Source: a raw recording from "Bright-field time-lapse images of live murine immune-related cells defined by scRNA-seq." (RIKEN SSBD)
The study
The depositors filmed single live mouse cells in bright field, then isolated each with an automated cell picker and assigned its type by single-cell RNA sequencing. One set covers three cell lines (T cell, leukemia, hematopoietic progenitor), the other primary blood CD4+ T, CD8+ T and B cells.

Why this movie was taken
It is one of many recordings pairing a cell's label-free appearance over time with its sequencing-defined type; it was not chosen for a particular event. This cell was typed as the T cell line; the three lines were apparently imaged as a mixture (inferred from the file name). No treatment, stimulus or control is recorded; medium, temperature and substrate are unknown. Single greyscale panel, transmitted light, one focal plane, Nikon Ti2-E, 20x objective. There is no reporter: brightness is optical contrast and depends on focus. 30 frames, 1 min apart, 0 to 29 min. The field is 32 x 32 µm, enlarged 4x from 100 x 100 px (0.08 µm per pixel as shown), with one fixed contrast and no frames dropped or averaged. The crop appears re-centred on the cell in each frame, so travel across the dish cannot be read.

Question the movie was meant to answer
What do the outline, size and internal bright-field texture of this cell look like over 29 min, and do they change?

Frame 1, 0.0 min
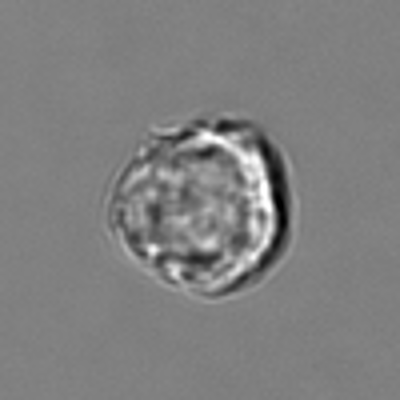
This is a single mouse cell, typed by sequencing as the T cell line. A lymphoid line cell of this kind keeps a large nucleus in a thin shell of cytoplasm holding mitochondria, vesicles and a few granules. Under its membrane lies an actomyosin cortex, whose tension rounds the cell while local actin assembly pushes out ruffles or lamellae and local weakness lets blebs form. In other T cells these shape changes take seconds to minutes, so one frame per minute should catch slower remodelling but miss brief events. The recording asks how stable outline, size and texture are without a known stimulus; with no label, organelle identities remain inferences.

At the start the cell is intact and mostly rounded, about 14–15 µm across, much larger than a typical resting blood T cell (roughly 6–7 µm) and in keeping with a growing, blast-like line cell. Its cortex is not uniformly taut: the outline is slightly angular, and a thin flap stands off one shoulder, probably a small ruffle or membrane fold. The mottled centre, partly framed by dark arcs, is probably the nucleus, with compact refractile bodies, perhaps vesicles or lipid droplets, near the edge. The strong rim on one side may mark a thicker, steeper flank, though focus could exaggerate it. No cleavage furrow or overt death-like blebbing is visible.

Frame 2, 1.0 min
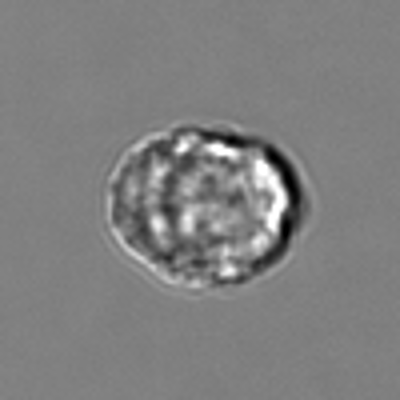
The cell reshapes within a minute, from nearly round to a short oval, so its cortex is being actively remodelled or the cell has tilted to show another profile. It is now about 16 µm long and 13 µm wide, while its projected area rises by only about 2–4%, which fits redistribution of contents better than marked swelling or shrinkage. Uneven actomyosin tension, squeezing the flanks while the ends yield, could do this. The flap on the shoulder is gone, probably folded back or retracted, and a shallow dent now marks the margin near the strong rim.

Inside, curved bands set off a cap of cytoplasm at the end opposite that rim, hinting that the nucleus lies off-centre. This might be early polarisation, but one interval cannot separate it from rolling. The granular texture is also rearranged and more contrasty, partly perhaps through a focus change. The outline remains continuous, with no furrow or large bleb.

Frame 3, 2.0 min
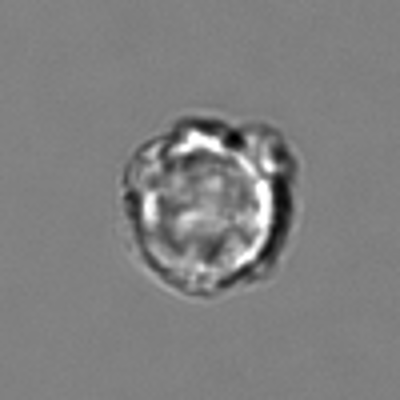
The cell gives up its oval shape and pushes out lobes instead, so its cortex is remodelling in local patches rather than holding one axis. The body is again about as wide as it is long (roughly 14 µm each way), which weakens the earlier hint of polarisation: the cytoplasmic cap has not persisted as a stable front or rear.

A rounded lobe about 4–5 µm across now stands off one shoulder, separated from the body by a sharp notch. A flatter, thin-edged one lies on the opposite shoulder, and a small tag sits low on the strong-rim flank. These could be blebs, where pressure pushes membrane outward over weakened cortex, or actin-driven ruffles; the largest holds refractile material, so it is not just clear fluid. Part of the change could be rolling.

The interior now shows a smoother disc of about 8–9.5 µm, probably mostly nucleus, with granular cytoplasm around it, though focus affects that boundary. A few lobes on an intact body do not by themselves indicate apoptosis.

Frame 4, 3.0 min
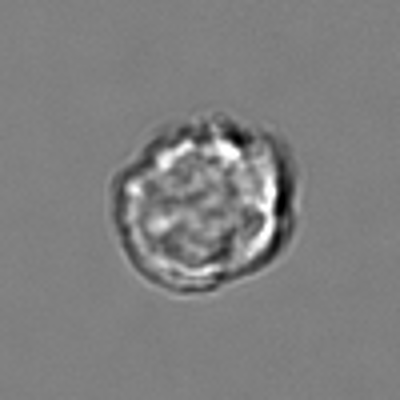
The cell draws its lobes back into the body within a minute, so the protrusions at 2 min were transient and reversible. The large shoulder lobe now merges with the flank, and its deep notch has shrunk to a shallow indentation. The opposite lobe has become a blunt corner, and the low tag is gone. Actin probably reassembled beneath the bulging membrane and myosin pulled it in, as in bleb retraction in other cells; a folding ruffle or rolling would look similar.

The cortex does not settle completely: the margin between the former lobes is now ragged, with tiny projections that may be microvilli or small ruffles. The body stays about 14–14.5 µm across, so the cell keeps its size while rearranging its surface.

Coarse mottling replaces the smoother central disc, so that disc's edge was a less reliable nuclear boundary than I suggested; organelle movement, cell tilt or focus could explain the change. Reabsorbed lobes and an intact outline make progressive apoptotic blebbing less likely.

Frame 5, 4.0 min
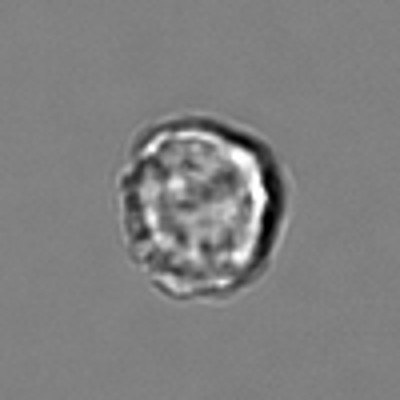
The cell now rounds up one half of its surface while the other half becomes rough, so cortical activity is still patchy and has changed sides. The margin that was ragged at 3 min and the blunt shoulder lobe have smoothed into a continuous arc. The flank opposite the strong rim, smooth a minute ago, has become a beaded, indistinct band about 2 µm deep, with a small step at its lower end. Local ruffling or small blebs there, with retraction elsewhere, could do this. A roughly quarter-turn of the cell, carrying the same ruffled patch round, would look much the same.

The strong rim stays on the same side while the surface is rearranged, so it may be partly optical rather than the thicker flank I suggested. The body is slightly narrower, about 13 by 14.5 µm, too little change to claim volume loss. The mottled interior has rearranged again, without a clear nuclear boundary.

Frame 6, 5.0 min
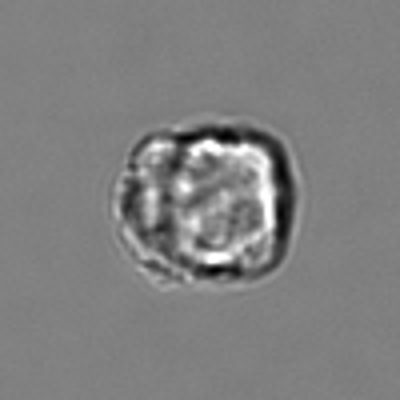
The cell now separates into a compact, thick-looking body and a thinner skirt of cytoplasm about 4 µm wide, on the flank that was rough at 4 min. A dark band divides the two, probably a fold or a step in thickness. The skirt carries a rounded bulge at one shoulder and a thin, double-edged flap along its lower margin, which fits cytoplasm and membrane spreading into a broad ruffle or lamella. Tilting of an off-centre nucleus could look similar.

The body is squeezed along its former long axis and widened across it, to about 14.5 by 13.5 µm, so the cell probably redistributes its contents without much volume change. This skirt lies on the same side as the 1 min cap, so asymmetry has returned, but stable polarity is not shown.

The strong rim now also runs along two further sides of the compact body, so it follows the cell's shape more than I allowed at 4 min. Despite the dividing band, no matching inward furrow suggests cytokinesis.

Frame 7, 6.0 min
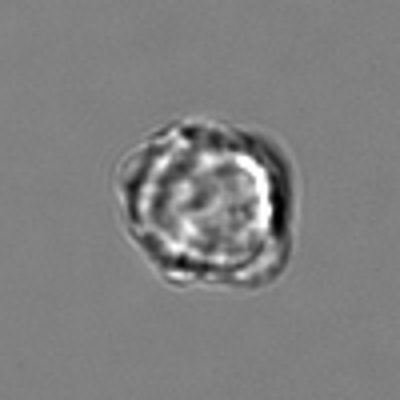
The cell abandons its one-sided skirt within a minute and now carries thin cytoplasm around most of its edge, so the asymmetry at 5 min was again short-lived. The dark dividing band has gone, which further argues against cytokinesis. A rounder core about 9–10.5 µm across now sits inside a narrow, uneven border.

That border bears a faint, thin flap on the shoulder where the skirt bulged, and a crescent about 2 µm deep along the lower margin, filling out a blunt, squarish corner beneath the strong rim. The flap looks like a sheet-like ruffle; the crescent could be a broad, low bleb or a lamella. Actin assembly or cortical yielding has probably shifted to these patches while the skirt was drawn in, although tilting would also recentre the core.

The core is close in size to the smooth disc at 2 min, modestly reviving the idea that it is mostly nucleus, though it is mottled now. Overall size stays near 14 µm, giving no sign of swelling or shrinkage.

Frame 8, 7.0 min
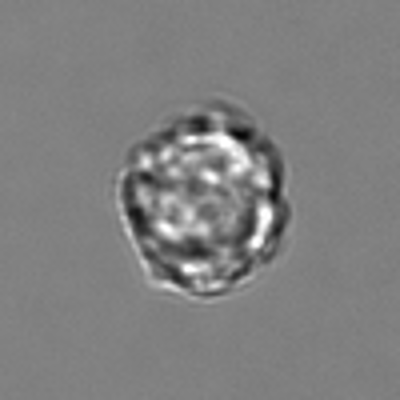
The cell keeps shifting its protrusions from patch to patch, drawing in the 6 min flap and squared-off corner while raising small domes elsewhere. One faint dome, about 4 µm wide and just over 1 µm high, now stands beyond the margin next to the strong rim; another low bump lies on the rim flank. Their smooth, shallow outlines fit small blebs over locally weakened cortex, though low ruffles are possible. The opposite flank has become smooth and nearly straight, perhaps under higher tension.

The strong rim has broken into an arc and a separate short bar, with the arc shifted part-way round the cell. Turning in place could explain that shift and carry the old corner into the flank bump, but less easily the new dome.

The core's outline has dissolved into scattered refractile spots, weakening its reading as a nucleus again. Without the dome, the body is about 14 by 15 µm, so no clear volume change is evident.

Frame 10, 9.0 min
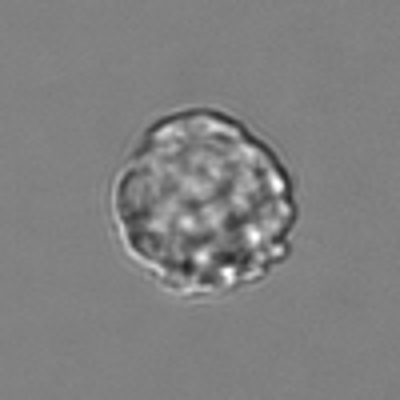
The cell takes in its shallow domes within a minute and then concentrates its fine surface activity on one flank, so the cortex remains restless without settling on a lasting front. At 8 min the margin where the larger dome stood is a smooth arc, while the rim flank carries a lobe about 3 µm across, set off by a dark cleft. By 9 min that cleft is gone, and a row of knobs about 1–1.5 µm across lies farther round the same flank. They are probably small blebs or ruffle tips; turning of the cell could have carried the lobe's patch there.

About a third of the way round from the knobs, the margin now bulges as a broad, low cap about 8 µm wide between two shallow shoulders, perhaps cytoplasm pushed beneath a yielding cortex. The strong rim has thinned to a fine edge and the interior looks finer-grained, so my thick-flank reading is weaker; focus may contribute. The body remains about 14–15 µm across, and the confined knobs do not suggest widespread apoptotic blebbing.

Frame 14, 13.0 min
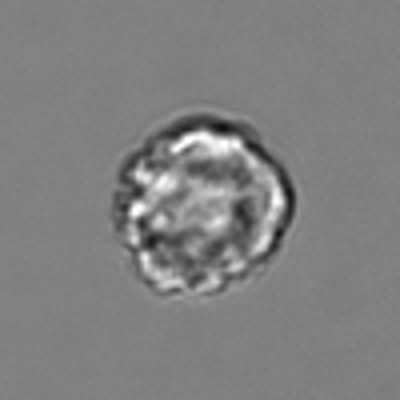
The cell goes through another cycle of loosening and gathering, and this time its surface activity favours one side for longer. The knobs seen at 9 min broaden by 10 min into a granular, ruffled band along the same side, while the opposite margin stays smooth. At 11 min the whole cell distorts into a lobed oval of roughly 16 by 13 µm, with a notch between two lobes. By 12 min it has a compact, flat-topped body trailing a ragged skirt about 4 µm deep on the formerly knobby side. That recurrence hints at brief polarity, perhaps a contractile body with ruffling cytoplasm at one end, though tumbling could contribute.

By 13 min the skirt is drawn in and the cell is nearly round, about 14.5 µm across, with knobs now mainly on a neighbouring flank. The strong rim returns along the smooth side. It has faced the same general direction since the start although lobes, skirts and texture have been rearranged around it, so illumination or focus probably explains much of it and a thick flank is the weaker reading. Reabsorption and stable size again argue against progressive apoptosis.

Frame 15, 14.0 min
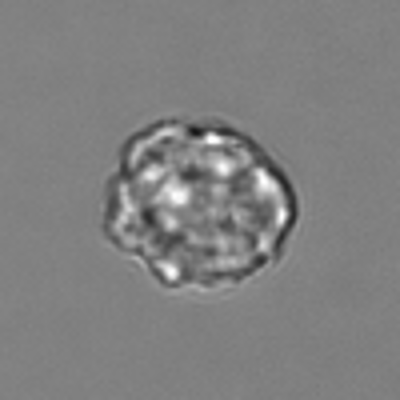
The cell swaps fine knobs for broader lobes on the same side, so its surface activity stays there for another minute but changes form. The beaded flank now carries a shallow lobe about 6 µm long and just under 2 µm high, with a notch at each end. The shoulder above has smoothed into an arc, and the lower knobs have mostly flattened, leaving a blunt corner around a refractile body. Neighbouring small blebs or ruffles may have merged as cytoplasm pushed beneath a yielding cortex.

Refractile spots, perhaps vesicles or droplets, again lie just inside this flank, but their pattern does not match that at 13 min well enough to follow individual bodies. They therefore cannot decide between local cortical remodelling and turning; the shared side of the activity only modestly favours remodelling.

The cell becomes a low oval, about 15.3 by 13.5 µm, without clear volume change. The strong rim has weakened and broken up, partly perhaps through focus.

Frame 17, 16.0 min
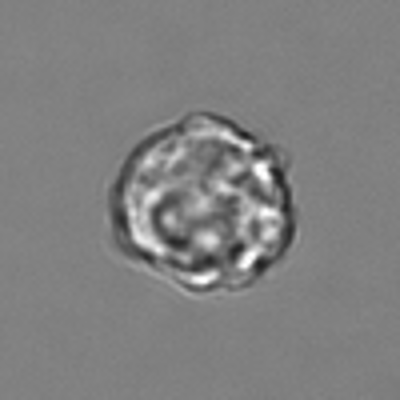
The cell ends the spell of one-sided surface activity, so the brief polarity suggested at 13 min did not mature into a lasting front or rear. At 15 min the lobed flank still bulges, while thin, double-edged cytoplasm appears along the lower margin and up the opposite side, probably a low ruffle or broad bleb. By 16 min the old lobe has flattened into a smooth arc, and the opposite side carries a small knob beside a notch, with a low cap nearby and shallow lobes below. Cortical tension and actin assembly have probably been redistributed around the cell, but no internal landmark can be followed through to 16 min, so turning could have carried active patches round.

Inside, a curved boundary now outlines a compartment about 7 µm across, set off-centre. It could be part of the nucleus or a fold around it, though a focus shift could also bring it out. The cell is again nearly round, about 14.5 µm across, without net swelling or shrinkage.

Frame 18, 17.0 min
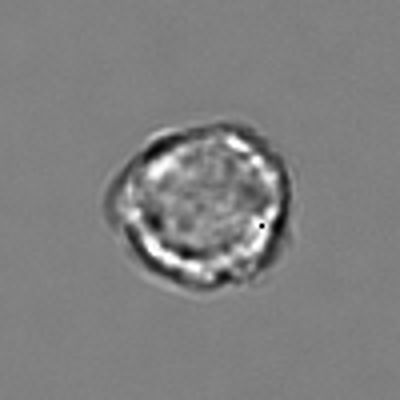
The cell pulls in most of its surface lobes and rounds up more smoothly, so its cortex has probably regained more even actomyosin tension. The low cap, the knob and its notch have merged into a nearly continuous margin. Activity persists in two patches: a small ruffled or blebbed spot remains among the former lower lobes, and a faint, low bulge about 4 µm long now stands off the opposite flank. The body is slightly flattened, about 14.8 by 13.2 µm, which fits reshaping or tilt better than clear volume loss.

Inside, a fine-grained disc about 9–10.5 µm across lies within a bright border. It resembles those at 2 and 6 min, supporting a large nucleus ringed by thin cytoplasm, although focus nearer mid-cell could produce the same view. The 7 µm compartment at 16 min was therefore probably a fold or a different optical section, not the whole nucleus. The tiny dark dot in the brightest border is probably intensity overflow, not a granule.

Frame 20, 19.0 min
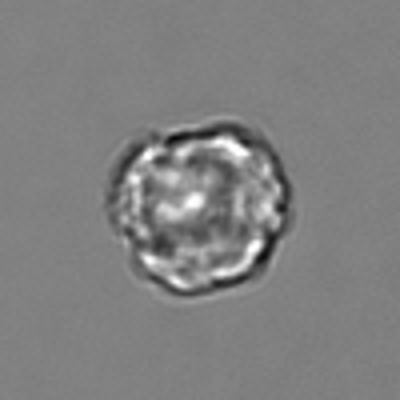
The cell runs another quick cycle of spreading and gathering, in which a small bulge grows into a broad skirt and is then drawn back. By 18 min the faint bulge on one flank has widened into a crescent about 2 µm deep, ragged toward its lower end, and the body is a 15.2 by 12.7 µm oval. Cytoplasm probably spread there as a ruffle or merging blebs, since growth begins at the existing bulge, although tilting could add to it. By 19 min the cell is rounder, about 14.6 by 13.8 µm, with a scalloped margin and a notch at one shoulder, as if cortical tension had recovered unevenly.

The fine-grained disc persists through 18 min while the outline changes, modestly strengthening its reading as the nucleus. At 19 min a bright, bent feature about 4 µm long crosses its centre, perhaps a nuclear fold or overlying vesicles, though a focus shift could reveal it. Overall size gives no clear sign of swelling or shrinkage.

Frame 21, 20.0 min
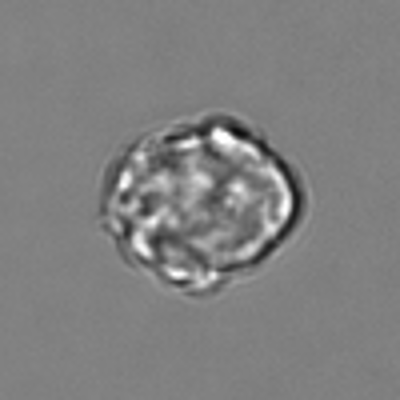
The cell becomes lopsided again: one flank tightens into a smooth arc while the opposite side loosens, so the uneven recovery of cortical tension at 19 min did not continue into full rounding. The scalloped flank is now a continuous, blunt curve with a strong rim, whereas the other side carries thin, faint-edged cytoplasm and a small tag. Between them, the lower margin bears a lobe about 5 µm wide, set off by a dark curved line and a notch. Contraction on the smooth side probably pushes cytoplasm toward weaker cortex, producing a bleb or ruffle, though tilting could contribute.

The bent central feature has gone, leaving scattered spots, two of them off-centre, so a stable nuclear fold is less likely than mobile vesicles or a change of focal section. The fine-grained disc has also lost its edge. The cell is longer, about 15.7 µm, and its projected area slightly larger, probably through spreading or tilt; swelling is not established. One lobe with a shallow notch does not indicate division.

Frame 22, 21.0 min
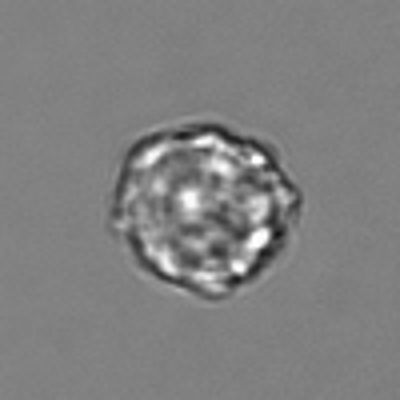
The cell gathers itself again within a minute, and its loose and tight flanks trade places. It shortens from about 15.7 to 14 µm, apart from a small point on one flank, so the larger outline at 20 min was reversible spreading or tilt rather than sustained swelling. The thin cytoplasm on the loose side has become a firm, continuous margin, and the lower lobe has merged into the body, leaving a blunt corner. Actomyosin has probably tightened the cortex there. The previously smooth flank is now angular, with a pointed projection about 1 µm high and a faint, thin edge below it, perhaps a new ruffle or small bleb.

A half-turn could swap the flanks too, but a small tag and the lower corner stay near their earlier places, which modestly favours local remodelling. Inside, a bright spot near the centre and refractile bodies near the newly loosened flank could be vesicles or droplets that moved or came into focus.

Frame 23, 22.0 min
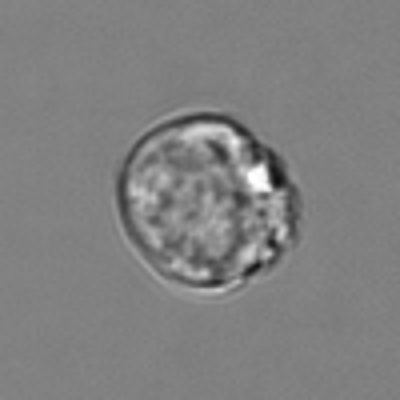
The cell sorts its surface into two zones: a taut, smooth cortex around roughly two-thirds of the outline, and a loose, active patch on the flank that had begun to loosen at 21 min. The tag and lower corner are gone, which fits actomyosin tightening there. The pointed projection and thin edge have given way to a knobbly, granular band about 3–4 µm deep. Small ruffles or blebs have probably spread from that site, as cytoplasm is pushed toward weaker cortex. The shared location favours growth in place, though tilting could add to it.

A fine-grained compartment about 9–11 µm across fills the smooth side, again fitting a large nucleus, now off-centre. A very bright body about 2 µm wide sits beside a dark patch in the active band; it may be a vesicle or droplet, or a steep fold acting as a lens. The cell stays about 14–15 µm across, so this is brief asymmetry without clear volume change, not yet stable polarity.

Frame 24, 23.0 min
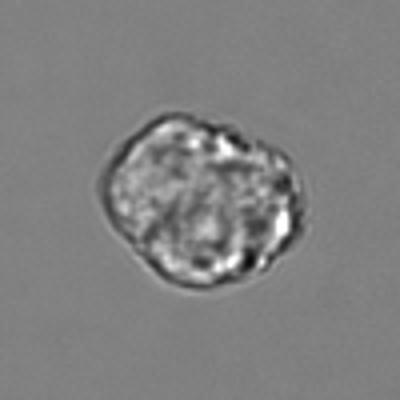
The cell's loose patch expands into a broad end lobe while the body lengthens into an oval of roughly 16 by 13.5 µm, so the brief asymmetry of 22 min lasts another minute and stretches the cell. The knobbly band has become a cap about 10 µm across its base and 3–4 µm deep, with a shallow notch at each end. Actomyosin tension along the flattened flanks probably pushes cytoplasm toward this weaker cortex, although tilting would also change the profile. The formerly smooth zone is less evenly taut, with straight stretches and a small kink on the far flank.

The single bright body is replaced by two elongated patches beside dark edges, near the upper notch and along the cap's outer margin. That favours lens-like membrane folds over one persistent droplet. The fine-grained compartment has lost its clear edge. Projected area rises by about 5–10%, to its largest so far. Since the body hardly narrows, the cap adds to the footprint, as expected if thin cytoplasm spreads outward or the cell flattens or tilts; swelling cannot be tested in one plane. The shallow notches without a crossing furrow do not suggest division.

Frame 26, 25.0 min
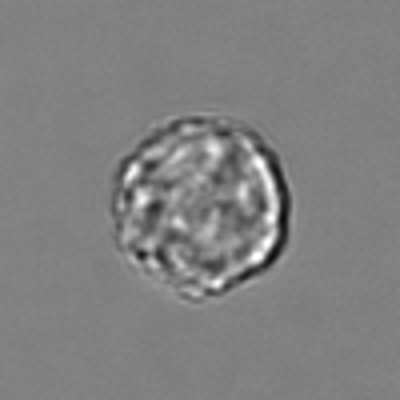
The cell draws its end lobe back and rounds up, so the elongation at 23 min did not become lasting polarity. By 24 min the cap is a ragged, faint-edged band about 8 µm long and 3–4 µm deep, filled with small ring-like spots that could be vesicles or blebs and ruffle tips seen end-on. The far side now bears a low shoulder with a shallow notch. By 25 min a smooth, strong-rimmed arc replaces the cap, while the opposite flank has become beaded and double-edged, with a thin flap about 2 µm long at the lower margin.

Actomyosin has probably tightened the cortex where the cap stood, as small ruffles or blebs form across the cell. The shoulder and the faint lower margin at 24 min suggest that side was already loosening, but a half-turn within that last minute could give the same exchange, and no internal spot can be matched to decide. The cell is again about 14–14.5 µm across, without clear volume change.

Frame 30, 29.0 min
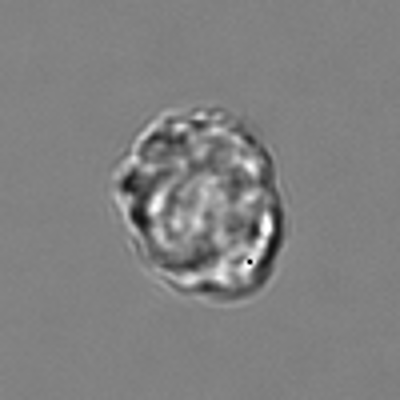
The cell ends the recording still remodelling, with the flank that was beaded at 25 min staying active for four minutes. Knobs about 1–1.5 µm across stand off it at 26 min, soften into granular texture at 27 min, and give way by 28 min to two adjoining lobes about 4 µm wide. By 29 min these have been largely drawn in, leaving a blunt point and a thin, double-edged margin below. Activity also reaches the adjoining end of the cell, which bears a lobed cap beside a sharp notch at 27 min and small knobs at 29 min. Pressure-driven blebs or ruffles over weakened cortex, then actomyosin retraction, would fit. The opposite flank keeps its strong rim but is dented at 26 and 27 min, so it is not uniformly taut. This persistence modestly favours local remodelling over free tumbling, though turning remains possible.

A dark curved boundary near the lower margin persists from 28 to 29 min, perhaps edging an off-centre nucleus. The cell is now about 16 by 12.5 µm, among its narrowest profiles, yet its projected area matches that at the start to within a few percent. Across 29 min outline and texture change repeatedly while size shows no clear trend, without completed division, stable polarity or progressive apoptosis.

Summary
This cell, typed as a T cell line, changes shape repeatedly while staying intact and about the same size. An actomyosin cortex probably drives this: tension rounds the body, while weak patches bulge as blebs or local actin assembly raises ruffles, and both are then drawn in. The cell starts nearly round (0 min), becomes oval (1 min), pushes out lobes (2 min) and reabsorbs them (3 min). A one-sided skirt forms at 5 min and is gone by 6 min. Knobs appear at 9 min, the whole cell becomes a lobed oval at 11 min, and activity favours one side until about 15 min, apart from a shift of flank at 13 min. The cell rounds up at 17 min, spreads again (18 and 20 min), then extends a broad end lobe (22–23 min). By 25 min that lobe is withdrawn and the opposite flank is active, staying so to 29 min. No asymmetry matures into a lasting front, and neither division nor progressive apoptosis is seen. Tumbling may contribute throughout, because the internal pattern rarely persists well enough between frames to follow the cell's orientation.

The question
The movie answers partly. Outline clearly changes, usually within a minute: near-round (0 min), skirted (5 min), lobed (2, 11, 14 min), lopsided (20 min), elongated (23, 29 min). Size stays broadly constant: the long axis is about 14–16 µm, the short axis 12.5–14 µm, and projected area stays within about 6% of its mean (roughly 157 µm², depending on where the edge is drawn) with no trend. It is largest when the end lobe spreads at 23 min, but one focal plane cannot measure volume. Texture also changes, between coarse mottling, scattered refractile spots and a fine-grained disc (2, 17–18, 22 min). Its biological meaning is unclear, because focus and turning alter it too and no organelle is labelled. Of three other recordings of the same line, two show similarly rounded, restless cells and one an elongated cell with a tail, so this behaviour is not unusual but is not the line's only one.

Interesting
1. The strong rim faces the same general direction in every frame, although protrusions arise in turn on almost every flank. It is probably largely an effect of illumination or focus, though a persistently thick flank is possible. The loosened flank often looks opposite to it (5, 20, 29 min) but not at 22–24 min, and outline roughness, a crude measure, shows no consistent relation to it. A thin, loose edge is also faint by nature, so a polarity axis is weakly supported at best. Imaging labelled F-actin and myosin in 3D, with a nuclear marker to track rotation, would test it.

2. Most individual protrusions vanish within 1–2 min, and the outline resembles its own past better than chance for about 2 min but not detectably by 3 min; occasionally an active flank lasts about four minutes (25–29 min). In other cells a bleb expands for 10–30 s and retracts over 1–2 min [PMC4632591], so these frames would catch most blebs only once or twice. Slow regional cortical weakness may host faster blebs or ruffles. Confidence is moderate for the timing and low for the mechanism. Imaging every 1–2 s with membrane and actin labels would distinguish actin-free blebs from ruffles. Blebbistatin should suppress blebs, whereas lowering Arp2/3 should replace ruffles with more blebs, as Arp3 knockdown does in primary T cells [PMC7028084].

3. A fine-grained or rounded central disc about 8–11 µm across recurs (2, 6, 17–18, 22 min), probably a large nucleus, sometimes off-centre. Its shifts might accompany cytoplasm moving into protrusions. Confidence is low to moderate. A live DNA dye with z-stacks would test this.

